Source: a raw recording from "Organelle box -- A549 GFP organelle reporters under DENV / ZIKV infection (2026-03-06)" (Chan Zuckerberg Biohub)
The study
Live human A549 lung adenocarcinoma cells, each well carrying one GFP-tagged organelle marker, imaged in 3D every 6 h on a spinning-disk confocal in two uninfected wells, one Dengue-virus well and one Zika-virus well.

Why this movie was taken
It is one of 9 Zika fields (well D2) with this marker, part of a survey of organelles under infection; uninfected (A2, B2) and Dengue (C2) fields share its display settings. It was not chosen for what it shows and may be uneventful. Left: GFP-TOMM70 (mitochondrial outer membrane), maximum projection that may not span the whole cell depth, gamma 0.7, brightest parts can saturate. Right: label-free phase of the same field, one plane. 0.353 µm per pixel. Four frames, at 0, 6, 12 and 18 h after the first; filming began a few hours after virus was added (exact delay and dose not given). No channel reports which cells are infected. Cells can move, divide or detach unseen between frames. No bleaching, drift or focus correction was added. Fields of one well may overlap and are not independent replicates.

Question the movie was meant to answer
In a Zika-exposed well, do the mitochondrial network, cell shape or cell number change over 18 h, and would uninfected wells show the same?

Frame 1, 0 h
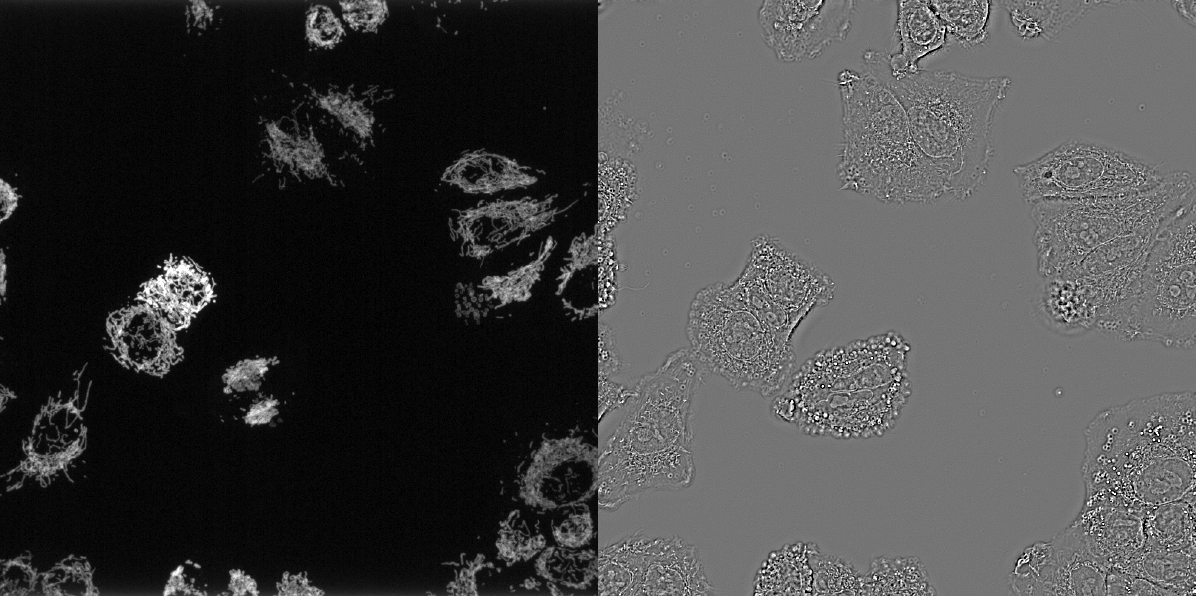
These A549 lung epithelial cells continually remodel their mitochondria: mitofusins and OPA1 join them into tubules, DRP1 cuts them, and microtubule motors spread them from around the nucleus. TOMM70, an outer-membrane import receptor, outlines this network. In other work it also helps MAVS antiviral signalling by binding Hsp90, which brings signalling proteins to the mitochondrion (PMC12667937). Zika replicates on remodelled ER, which contacts mitochondria, and published studies report elongation in hepatoma cells but fragmentation in retinal cells (PMC7381349). The experiment asks whether this balance, or cell survival, shifts over 18 h.

Most cells now look adherent and well spread in small islands, with long, branching tubules wrapped around dark nuclei and reaching into the cytoplasm, so fusion and transport appear intact. GFP-TOMM70 brightness differs strongly between neighbours, probably from uneven expression and cell thickness. One exception lies beside a dense network in the right island: mitochondria there are separate rings about 1.5 µm across, as expected if they have swollen into spheres with labelled outer membranes, and phase shows a coarsely granular, rounded body. That suggests local stress or a dying cell. In the centre, two compact clumps of mitochondria accompany two elongated nuclei pressed together inside one granule-rimmed outline, so this is probably a pair left by a recent division. The brightest network also covers two nuclei, so it is a touching pair or one binucleate cell. None of this can be assigned to Zika, since infection is unmarked, filming began after virus addition, and uninfected wells may contain such cells.

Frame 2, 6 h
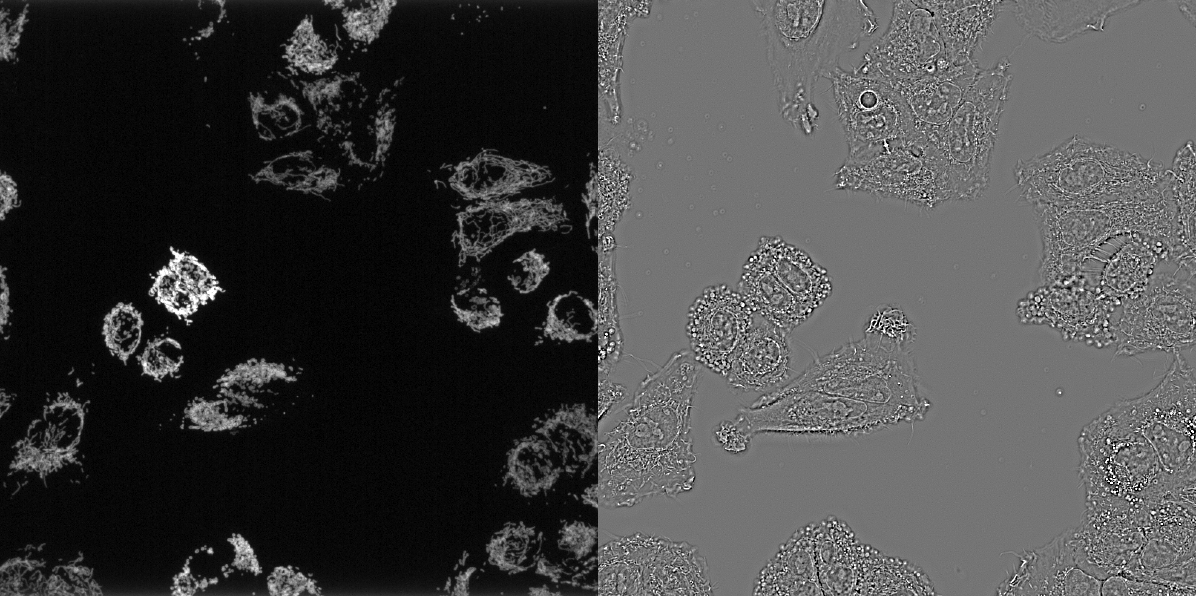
Proliferation probably dominates this interval. Two broad cells near the top, with one nucleus each, have become four smaller cells on the same patch. Three more single-nucleus cells now appear as pairs: the brightest cells' neighbour, the dense-network cell of the right island, and the large cell at the edge of the lower-right group. Mitosis itself fell between frames, so these are inferred divisions, but the right-island products are rounded and granular, with thin fibres trailing from one, as retraction fibres do after mitotic rounding. The brightest network still covers two nuclei, as at 0 h, so nothing shows that it divided. The central pair has spread into an elongated shape, and its refractile granules lie mostly in knobs at the ends, perhaps blebs or retracting edges.

Mitochondria in the central and bright pairs are shorter and rounder, while the neighbour's new daughters and most other cells keep tubules. In other cells, CDK1 activates DRP1 at mitosis and tubules fuse again afterwards, so incomplete re-fusion could explain the central pair; stress or infection could too. The left group is more compact and granular, possibly with more lipid droplets or vacuoles, or because daughters have not yet respread. A few faint rings remain beside the lower right-island daughter, in an area now crowded with that rounded cell's granules, so whatever held them has not clearly gone. Nothing here is specific to Zika.

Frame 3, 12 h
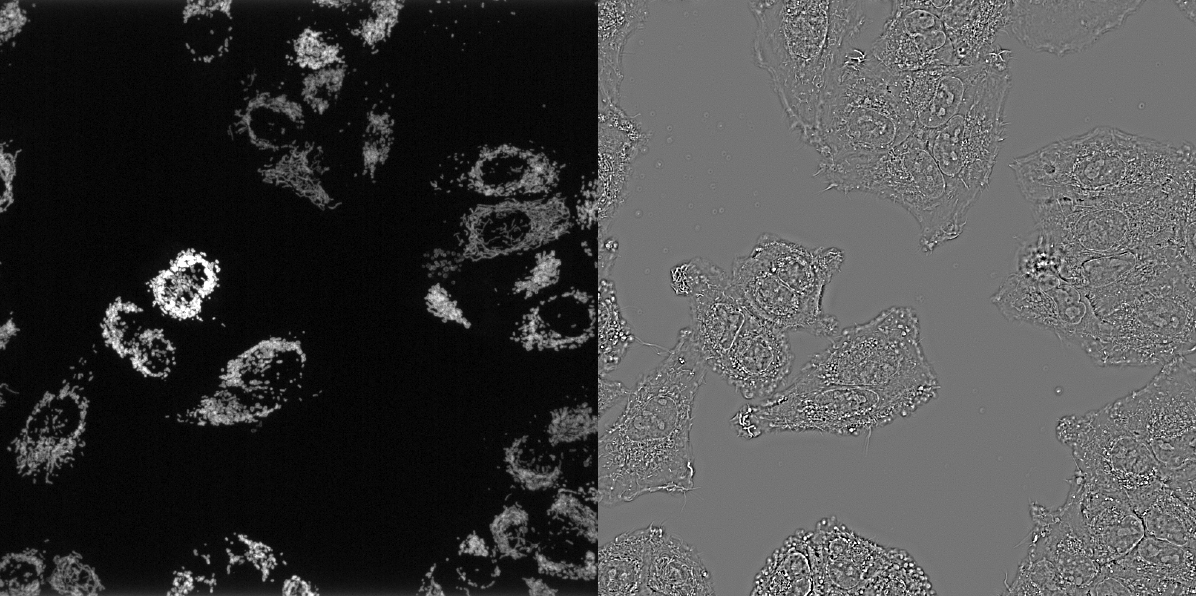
Mitochondria are shifting from tubules towards short rods and spheres in more cells, consistent with fission outpacing fusion, perhaps with some swelling. The change is patchy: the topmost cell of the right island, which shows no sign of having divided, has lost its long tubules for short pieces around the nucleus, roughly halving their measured length, while the cell directly below keeps long tubules. The daughters in the left group, still tubular at 6 h, now hold mostly dots. Shortening in an undivided cell and after daughters had regained tubules makes incomplete re-fusion a weak explanation. Zika, metabolic stress or imaging stress could contribute; this field alone cannot separate them.

The ring-shaped mitochondria are clear again, beneath a refractile cluster and beside the compact network of the lower right-island daughter, which has spread and shows a plain nucleus. The rings are therefore probably not that daughter's own network; they may belong to a dim, stressed cell or a remnant that persisted beside it. The left group has lost many granules and extended ruffled edges, so its earlier compaction was at least partly reversible, as expected when daughters respread. The bright pair's mitochondria still encircle two nuclei with a contour between them, leaving two touching cells or one binucleate cell open. I see no clear cell loss.

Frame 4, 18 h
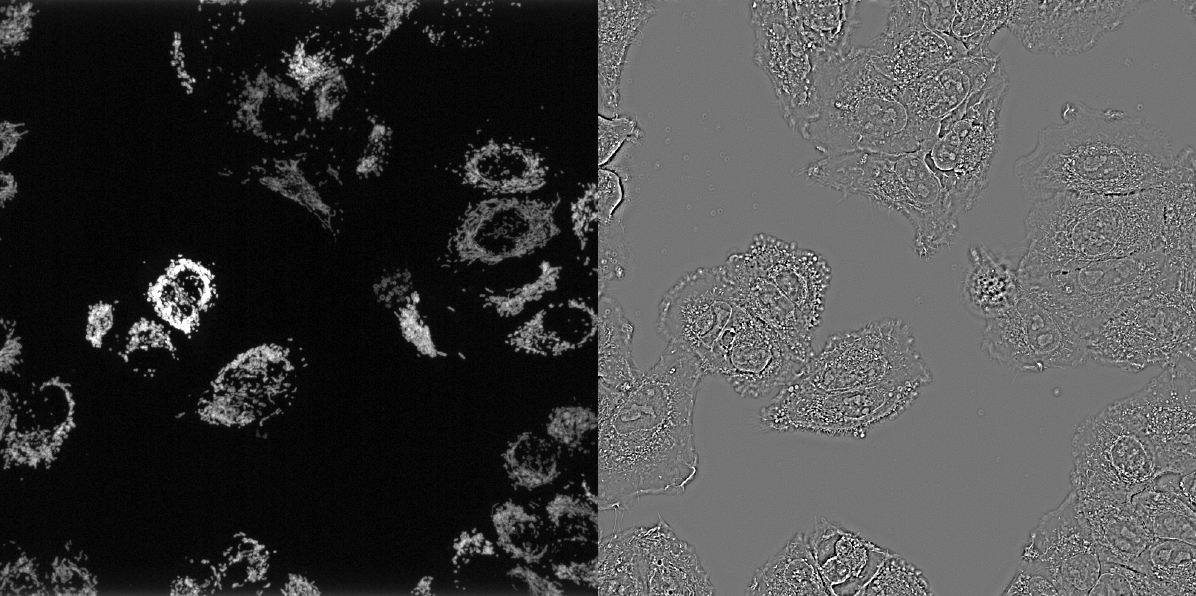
Mitochondria stay short overall, with little further field-wide change since 12 h, but single cells still switch. In the upper island, the cell whose tubules ringed its nucleus at 12 h now holds dim, scattered dots and short rods, while the cell directly below keeps long tubules, now drawn along its narrowing tail. This fits a local tilt towards fission, or swelling of short pieces, rather than a synchronous switch. Mitochondria in the central and bright pairs are still short, and one right-island cell still has a well-connected network. Uninfected fields filmed alongside still hold mostly tubular networks at this time, which weakens culture time or routine imaging as the whole cause, though one Zika well cannot prove that the virus did it.

The ring-shaped mitochondria persist as dim, separate spheres within a rounded, granular body that has been displaced outward together with the neighbouring daughter, supporting a damaged cell or remnant attached to it; the daughter's dense network has elongated.

Cell shape keeps changing: the left group has drawn in its ruffled lobes and rounded its outline, with granules again along part of its rim, and a few cells elsewhere have sharply contrasted, possibly retracting edges, which uninfected fields also show. I see no widespread detachment over 18 h, and cells cover more of the field than at the start. Uneven infection could explain the patchy mitochondria, but so could cell-cycle differences, and a stain for viral antigen would be needed to choose.

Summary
A549 cells balance mitochondrial fusion against DRP1-driven fission while motors spread the network along microtubules. GFP-TOMM70 outlines the result. At 0 h most cells hold long, branching tubules, apart from a few with compact clumps and one body with ring-shaped mitochondria. By 6 h two upper cells have become four, and single cells in the left group, the right island and the lower-right group have become pairs, so division probably dominated this interval, although no mitosis was caught. Mitochondria shorten in only a few cells by then. The main shift falls between 6 and 12 h, when rods and small spheres become widespread; at 18 h the field is about the same, with single cells still switching and some in the upper and right islands keeping connected tubules. This fits fission outpacing fusion, with possible swelling, cell by cell. Slow recovery from division explains it poorly, because an apparently undivided cell shortens its mitochondria and daughters that were tubular at 6 h shorten theirs later. Cells meanwhile compacted, ruffled and respread, and most stayed attached. TOMM70's import and antiviral roles were not measured here.

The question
Largely answered for this field, not for the virus. The mitochondrial network does change, unevenly between neighbours: the mean length of separable pieces falls by about a fifth over 18 h, and by about a third in a second Zika field, against 2 to 9% in three uninfected fields from wells A2 and B2. The ranking held under three detection settings, but the uninfected fields are more crowded, so overlap may hide some shortening, and one Dengue field was in between (12%). Cell shape changes throughout without a common direction. Cell number rises between 0 and 6 h and cell-covered area grows from 44 to 59%; the three uninfected fields also filled in, by a similar factor, with no widespread loss in either. So uninfected cells share the growth and shape changes but show much less mitochondrial shortening. With one Zika well, unmarked infection and fields that may overlap, this is consistent with a virus effect, as in retinal cells, where Zika fragments mitochondria (PMC7381349), but a well-to-well difference is not excluded.

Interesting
1. Ring-shaped mitochondria, about 1.5 µm across, appear in one granular body at 0, 12 and 18 h, only faintly at 6 h, and end nearly 30 µm from where they began, beside a daughter of the neighbouring cell. This may be a damaged cell or remnant that neighbours retain and carry. I am fairly confident of the rings, less so that it is one persistent body. Membrane-potential, matrix, caspase and membrane dyes with frequent 3D imaging would test viability and engulfment.

2. The elongated left cell stays spread in phase while its long peripheral tubules at 0 h give way to shorter, mostly perinuclear mitochondria, forming an arc by 18 h. Inward transport or fission could do this without whole-cell retraction. Confidence is moderate, since thin, dim tubules could be missed. Tubulin co-imaging, photoactivation and viral-antigen staining would help.

3. The brightest mitochondrial network covers two nuclei in every frame from 0 h. It may be one binucleate cell, which would mean an earlier failed cytokinesis, or two cells that stay in contact for 18 h. Confidence in two nuclei is good, in one shared cytoplasm low. DNA and membrane labels would distinguish them, and uninfected wells would give the background rate.

